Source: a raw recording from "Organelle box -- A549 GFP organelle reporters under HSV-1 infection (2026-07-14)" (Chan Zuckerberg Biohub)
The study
Live human A549 lung adenocarcinoma cells, each well carrying one GFP-tagged organelle marker, were left uninfected or infected with mCherry-tagged herpes simplex virus 1 at MOI 3 and imaged on a spinning-disk confocal.

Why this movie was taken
It is one of 18 uninfected fields (wells A4, B4) for comparison with 32 infected fields carrying the same marker. The collection pairs organelle and label-free images; nobody chose this field for what it shows. Top left: GFP-tagged MAP1LC3B, a marker for autophagosomes, as a maximum projection that may not span the cells' whole depth. Top right: label-free phase, one plane. Bottom left: the virus's mCherry channel, one plane. Bottom right: Hoechst (DNA), one plane. Seven frames, at 0, 3, 6, 9, 12, 15 and 18 h after virus was added to the infected wells; 0.351 µm per pixel. Cells can move, divide or detach unseen between frames. Fluorescence is shown at fixed contrast with gamma 0.7, and the brightest parts can saturate. Bleaching, drift and focus are not corrected.

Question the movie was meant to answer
Without virus, how do the LC3B signal, cell shape, cell number and nuclei look over 18 h, and does anything change?

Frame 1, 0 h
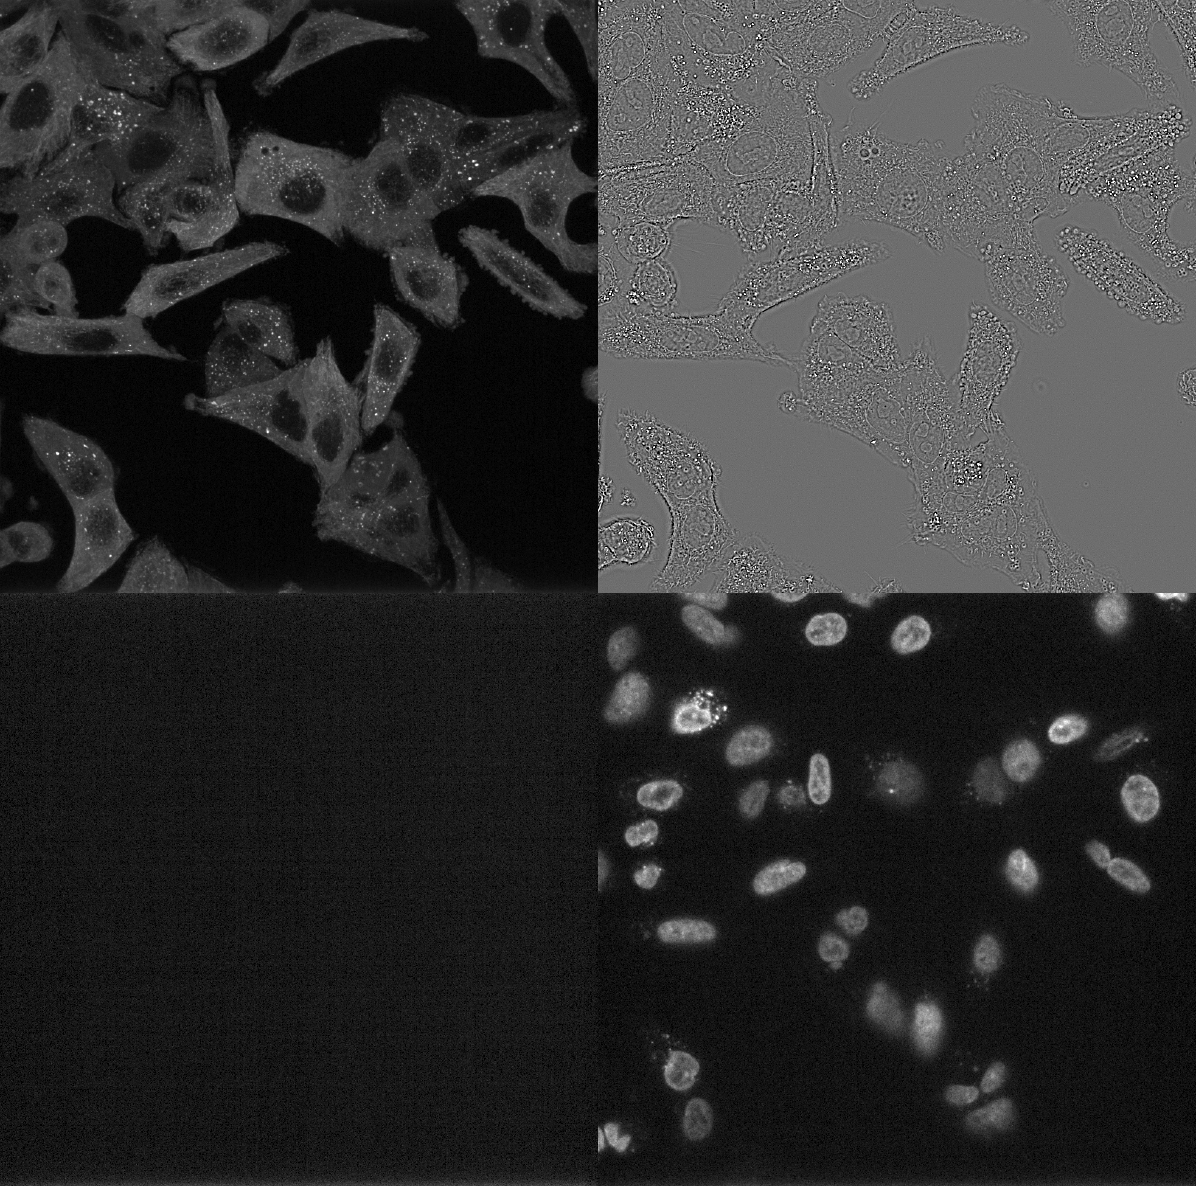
These human lung carcinoma cells are running baseline autophagy. Cytosolic LC3B is conjugated to lipid on forming autophagosomes, which enclose cargo and fuse with lysosomes, where the contents and the inner-membrane LC3B are degraded. GFP-LC3B therefore reports both a diffuse pool and membrane-bound puncta, and the puncta number reflects the balance of formation and clearance, not flux itself. HSV-1 is known to interfere with autophagy, so this virus-free field shows what culture, growth and imaging do alone; the empty mCherry channel fits its uninfected status.

At 0 h, most cells are flattened, polygonal or spindle-shaped, in loose clusters with open substrate to spread or divide into. Diffuse LC3B fills the cytoplasm and is weaker over nuclei, while puncta vary from sparse to abundant between neighbours, suggesting uneven basal autophagy. Most nuclei are smooth interphase ovals, and I see no clear mitotic figure. Some are lobed or carry small buds, as is common in aneuploid cancer lines; one lower-central cell has three nuclei. Two small, rounded, adjoining cells at the left edge have compact, irregular nuclei that LC3B still outlines; they may be recent daughters or not yet fully attached, and nothing marks them as dying. One upper-left cell combines clustered LC3B puncta, dense phase granules and Hoechst-positive specks beside its nucleus, probably dye or DNA in lysosome-related vesicles.

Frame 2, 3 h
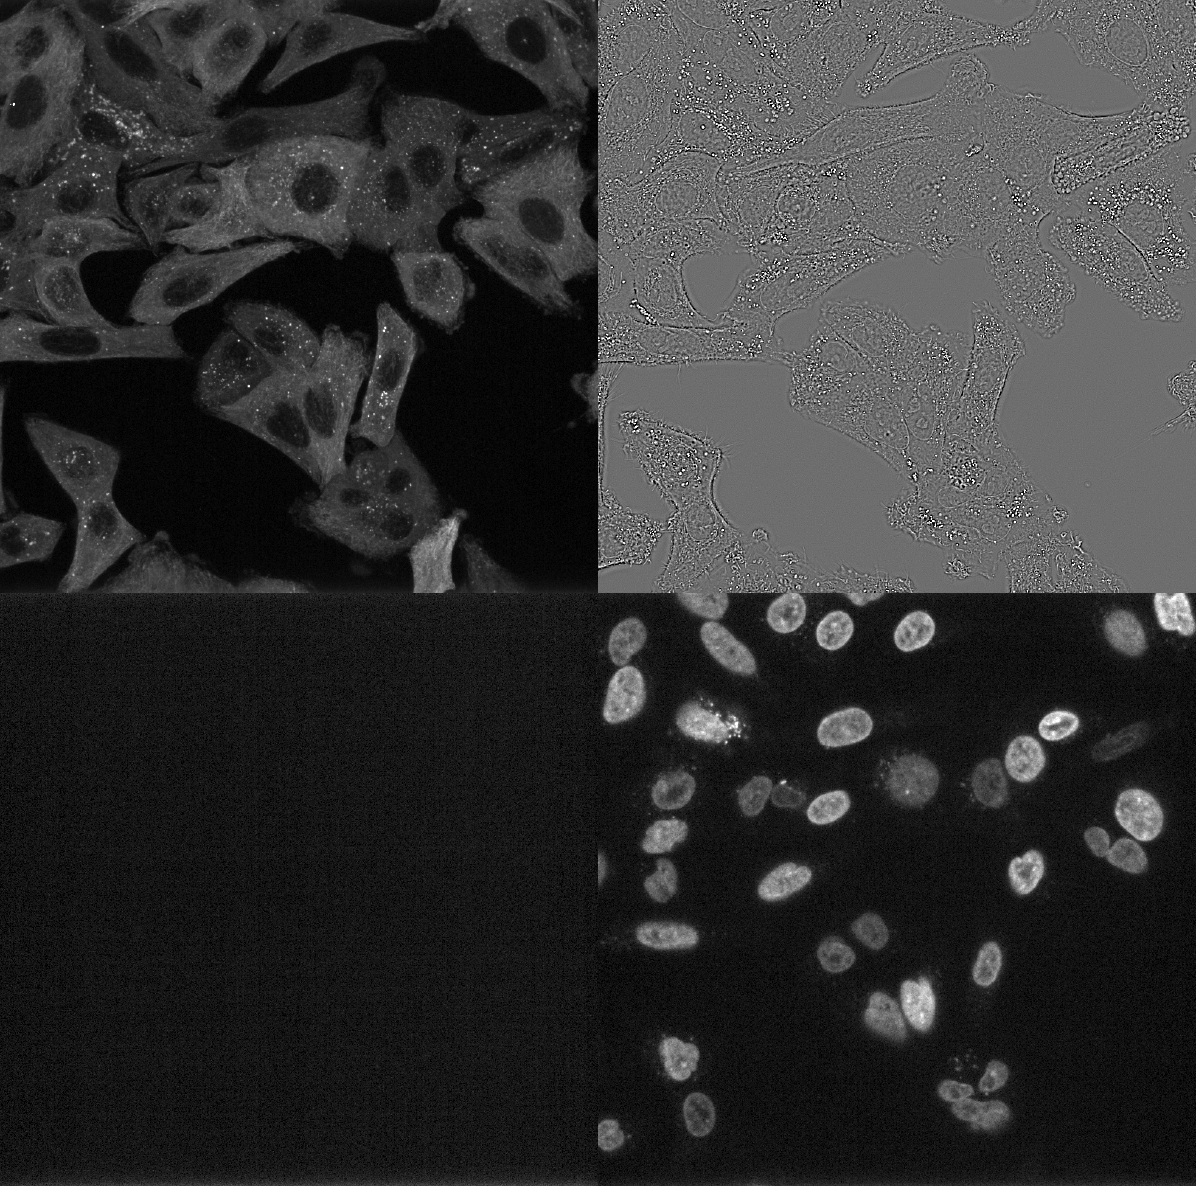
The cells are spreading and crawling while basal autophagy continues at an uneven level. Several narrow cells have broadened and gaps in the upper cluster have narrowed, so cells now cover about 60% of the field, up from 52%; in the upper cluster, an elongated cell now bridges space between neighbours. Actin-driven protrusion and new adhesions probably power this.

The two small rounded cells at the left edge have flattened and their nuclei have opened out, as expected of viable cells. A rounded cell at lower left has also spread. They may be recently divided or still settling, but no division was captured.

Many cells show fewer or dimmer LC3B puncta over a persistent diffuse pool, including the formerly spindle-shaped cell at the right; bright puncta per cell area are down by about a fifth. Reduced formation, faster clearance or simple thinning of spreading cells could explain this. Focus could contribute, but bleaching is a weaker explanation because the diffuse signal has not dropped. The cell with Hoechst-positive specks keeps its LC3B cluster. Nuclei look larger and crisper, partly because focus is better; none is clearly mitotic, and mCherry remains empty.

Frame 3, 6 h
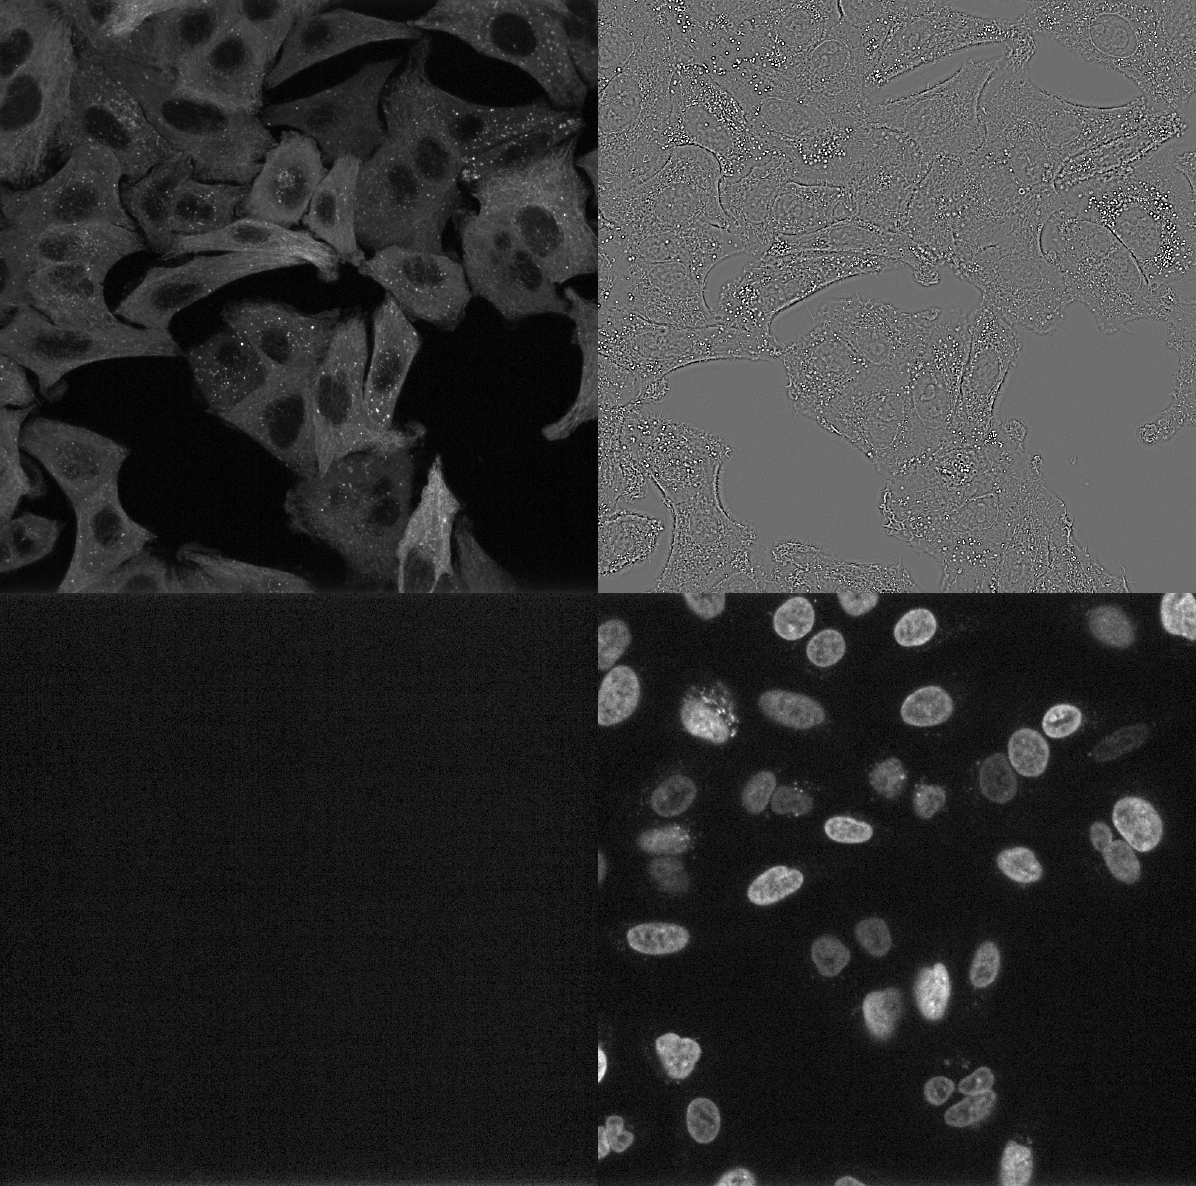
At least one cell has gone through mitosis and cleaved. The broad central cell with a large, round nucleus at 3 h is replaced by two adjacent smaller cells, each with a smaller, evenly stained nucleus, and a boundary runs between them in both LC3B and phase. The mother was probably in G2 or just entering mitosis; rounding, chromosome segregation and furrowing all fell between frames. Abscission, the final cut, cannot be resolved here. Both daughters have Hoechst-positive specks beside their nuclei, as the mother did, so vesicles were probably shared between them. Their diffuse pool is similar to the mother's, but together they carry only about a third to a half of her LC3B puncta, consistent with the repression of autophagosome formation reported during mitosis (PMC7138195).

Neighbours are still migrating: the cell just left of the mother now stretches below the daughters, and the bridging cell has moved into the upper gap. Other cells are entering from the edges.

LC3B puncta have faded further in many cells, including the cluster in the speck-bearing cell, but stay abundant in the upper-right cell. Across the field, bright puncta per cell area are down by over 40% since 0 h, while the diffuse pool is only about 10% dimmer. This fits lower or faster-cleared autophagosome load, with spreading also diluting puncta; bleaching and focus may contribute but are unlikely to explain it all. mCherry stays empty, and I see no clear cell death.

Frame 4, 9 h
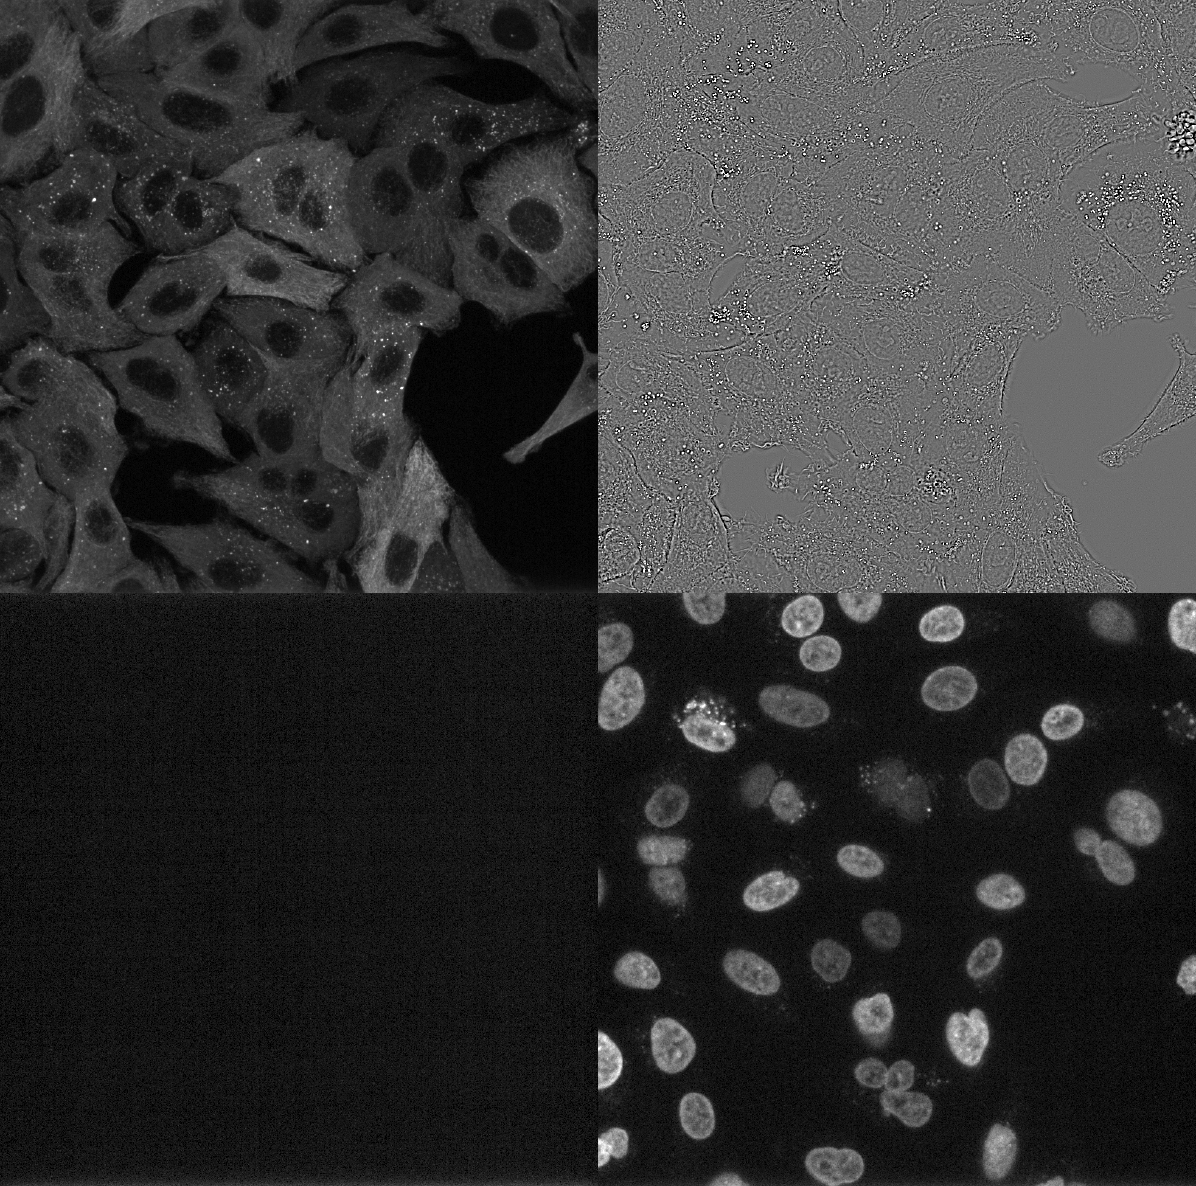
The two central daughters of the division inferred at 6 h now look like one broad, binucleate cell: their nuclei lie side by side, ringed by shared speckled material, and I see no LC3B-dark boundary between them. The furrow may have regressed before abscission, although closely overlapping daughters remain possible. Puncta in this cell are prominent again, two to three times the combined number in the daughters at 6 h and close to the mother's density, as expected if autophagosome formation resumes after mitosis.

Migration is turning loose clusters into a more continuous sheet, which now covers roughly three-quarters of the field. Cells from the upper and central groups have met, the lower gap has shrunk, and the bright spindle-shaped cell at lower right has spread into a fan. This probably reflects protrusion into free substrate and new contacts.

The autophagosome load is no longer declining: LC3B puncta are prominent in several left and central cells, and bright puncta per cell area across the field have stopped falling. That weakens bleaching as the sole explanation for the earlier fading.

At upper right, the elongated, granular cell is no longer in place; a compact granular clump with Hoechst specks lies at the edge, possibly that cell rounding or dying.

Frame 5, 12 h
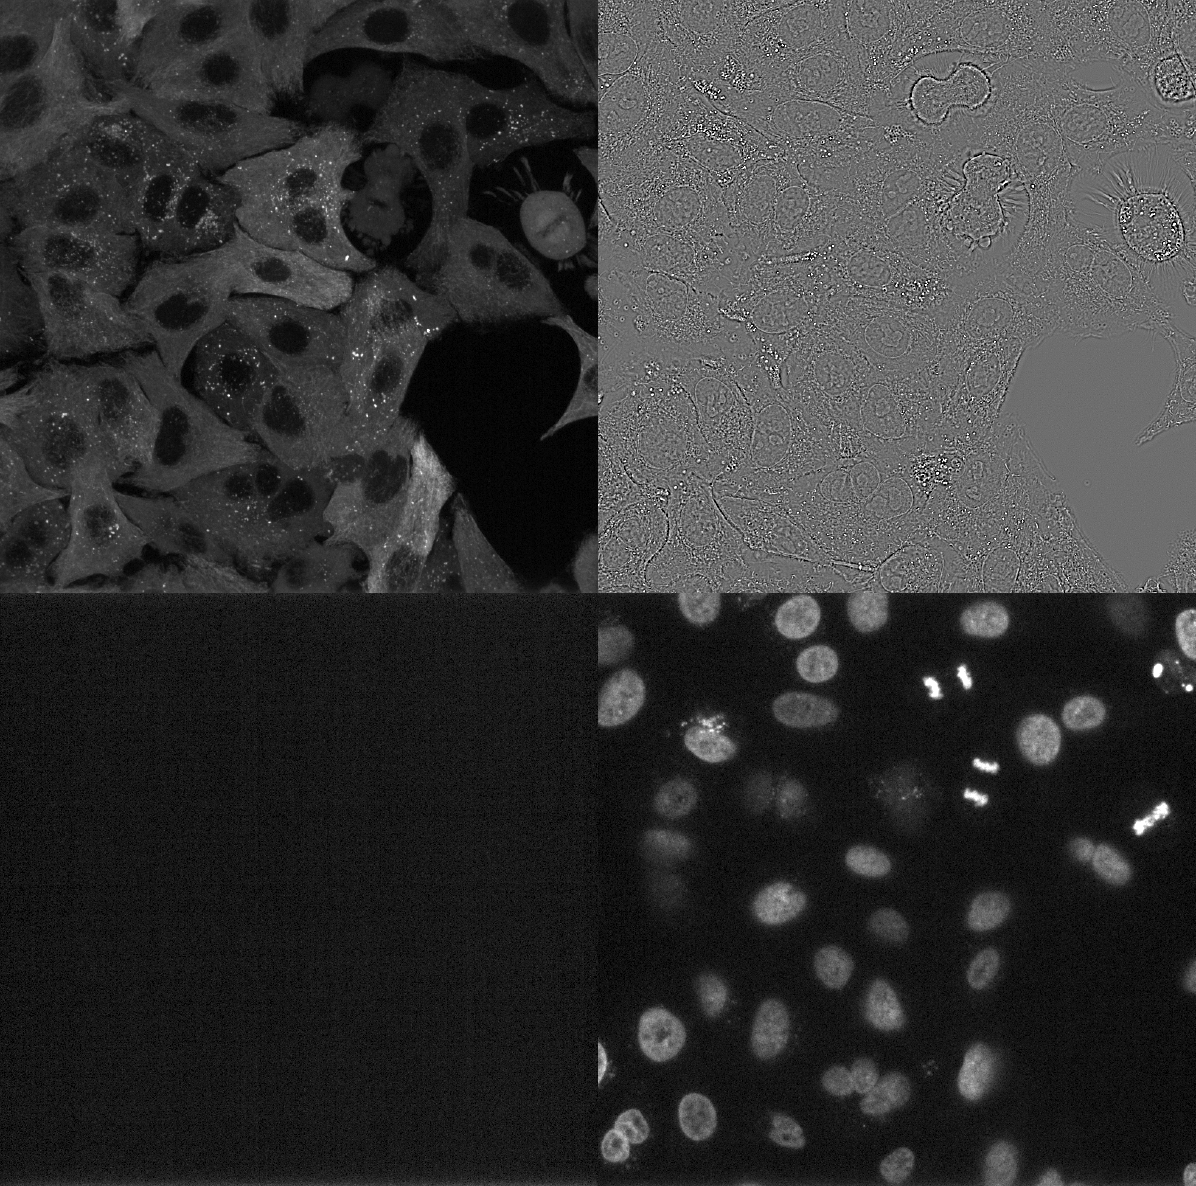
Three cells are now in mitosis, so this virus-free population is cycling. Two cells that were flat and interphase at 9 h are in late anaphase or telophase: each has two compact chromosome sets and a pinched, dumbbell-shaped outline, presumably from an actomyosin furrow. The granular cell with the large round nucleus at right is in metaphase, its chromosomes aligned in a plate. It has rounded, leaving retraction fibres that mark its former adhesions, and its neighbours have not yet filled the exposed substrate.

In all three, diffuse LC3B no longer outlines a nucleus, as expected after nuclear envelope breakdown, and puncta are sparse. Autophagosome formation is reported to fall in mitosis, but rounding and projection depth could also hide puncta. Interphase neighbours keep theirs.

The binucleate cell still shows no boundary between its nuclei, supporting failed cytokinesis. The upper-right clump is now a rounded body with dense Hoechst-positive fragments and little LC3B, making apoptosis likely. Elsewhere, the lower-left gap has largely closed. mCherry stays empty.

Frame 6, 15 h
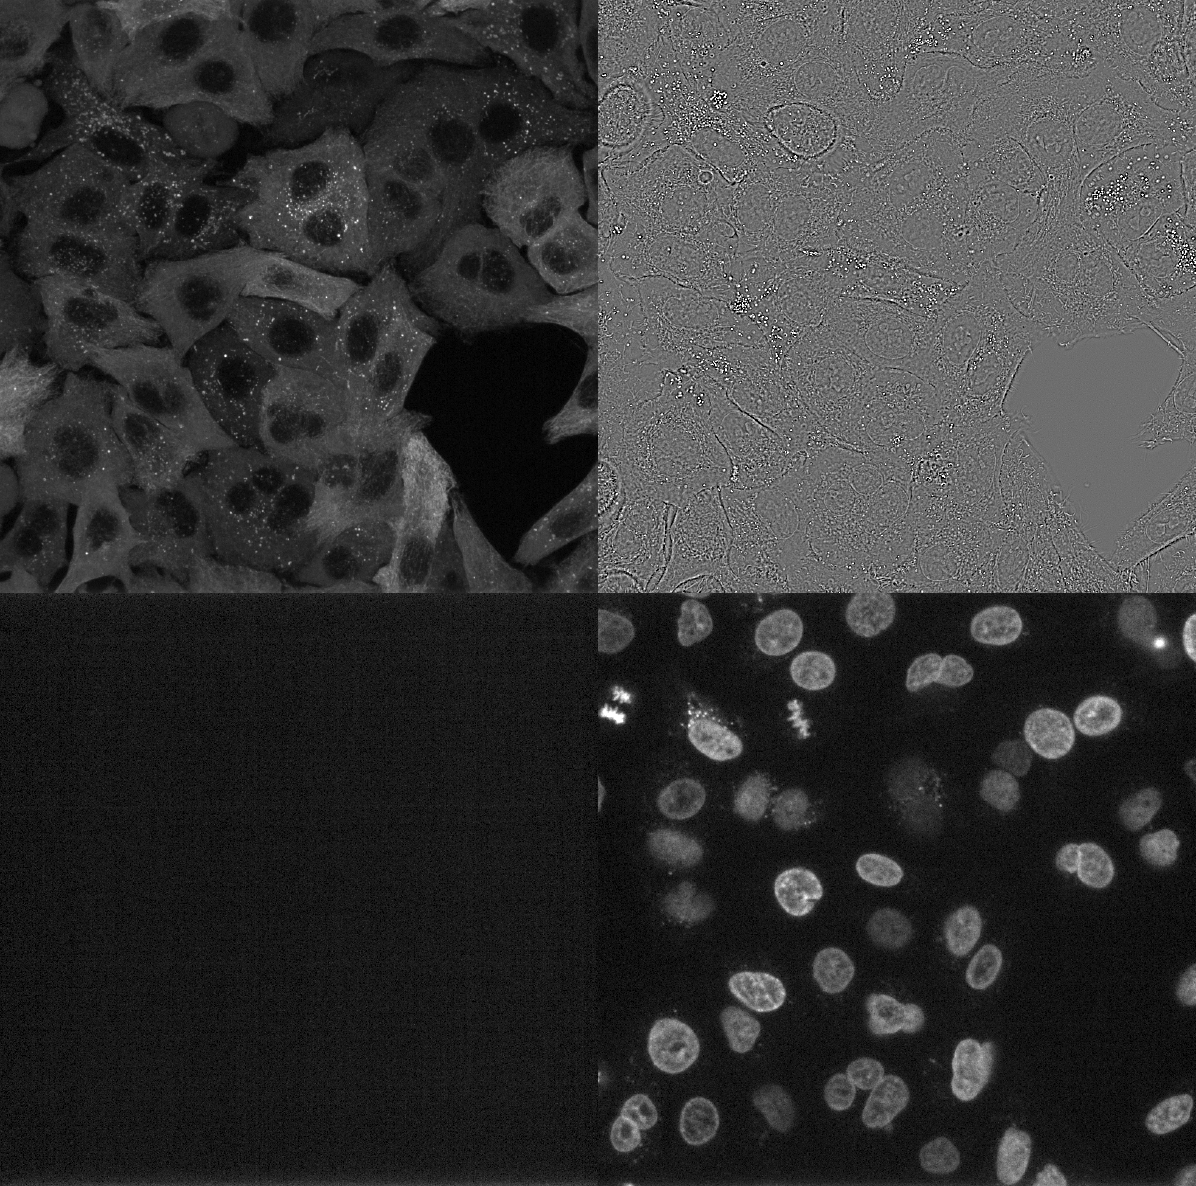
All three cells that were mitotic at 12 h have left mitosis: chromosomes have decondensed, and LC3B-dark nuclei show that envelopes have reformed. The metaphase cell divided most clearly. Its two daughters meet at a visible boundary, each carries some of the mother's phase-dense granules, and both have respread over the substrate bared by rounding. The two anaphase/telophase cells also flattened, but their sister nuclei lie close or touching without a clear boundary, so abscission is unproven.

LC3B puncta have returned in the progeny of all three. Each had about two to five at 12 h and now carries about twenty, similar to or above the interphase number at 9 h. That fits autophagosome formation restarting after mitosis, as reported with earlier-stage markers (PMC7138195), although flattening also makes puncta easier to see.

Two more cells have now entered mitosis, so cycling continues: one at the left edge is in anaphase, and one at upper left has rounded, with chromosomes in a ragged plate, probably metaphase or late prometaphase. A third, cut off by the left edge lower down, has also rounded, but its chromosomes are out of view. All have mostly diffuse LC3B, while interphase neighbours, including the binucleate cells, keep their puncta.

The apoptotic body has dwindled to one bright DNA fragment, perhaps through dispersal or engulfment by neighbours. Cells have narrowed the remaining gap by about a fifth; mCherry stays empty.

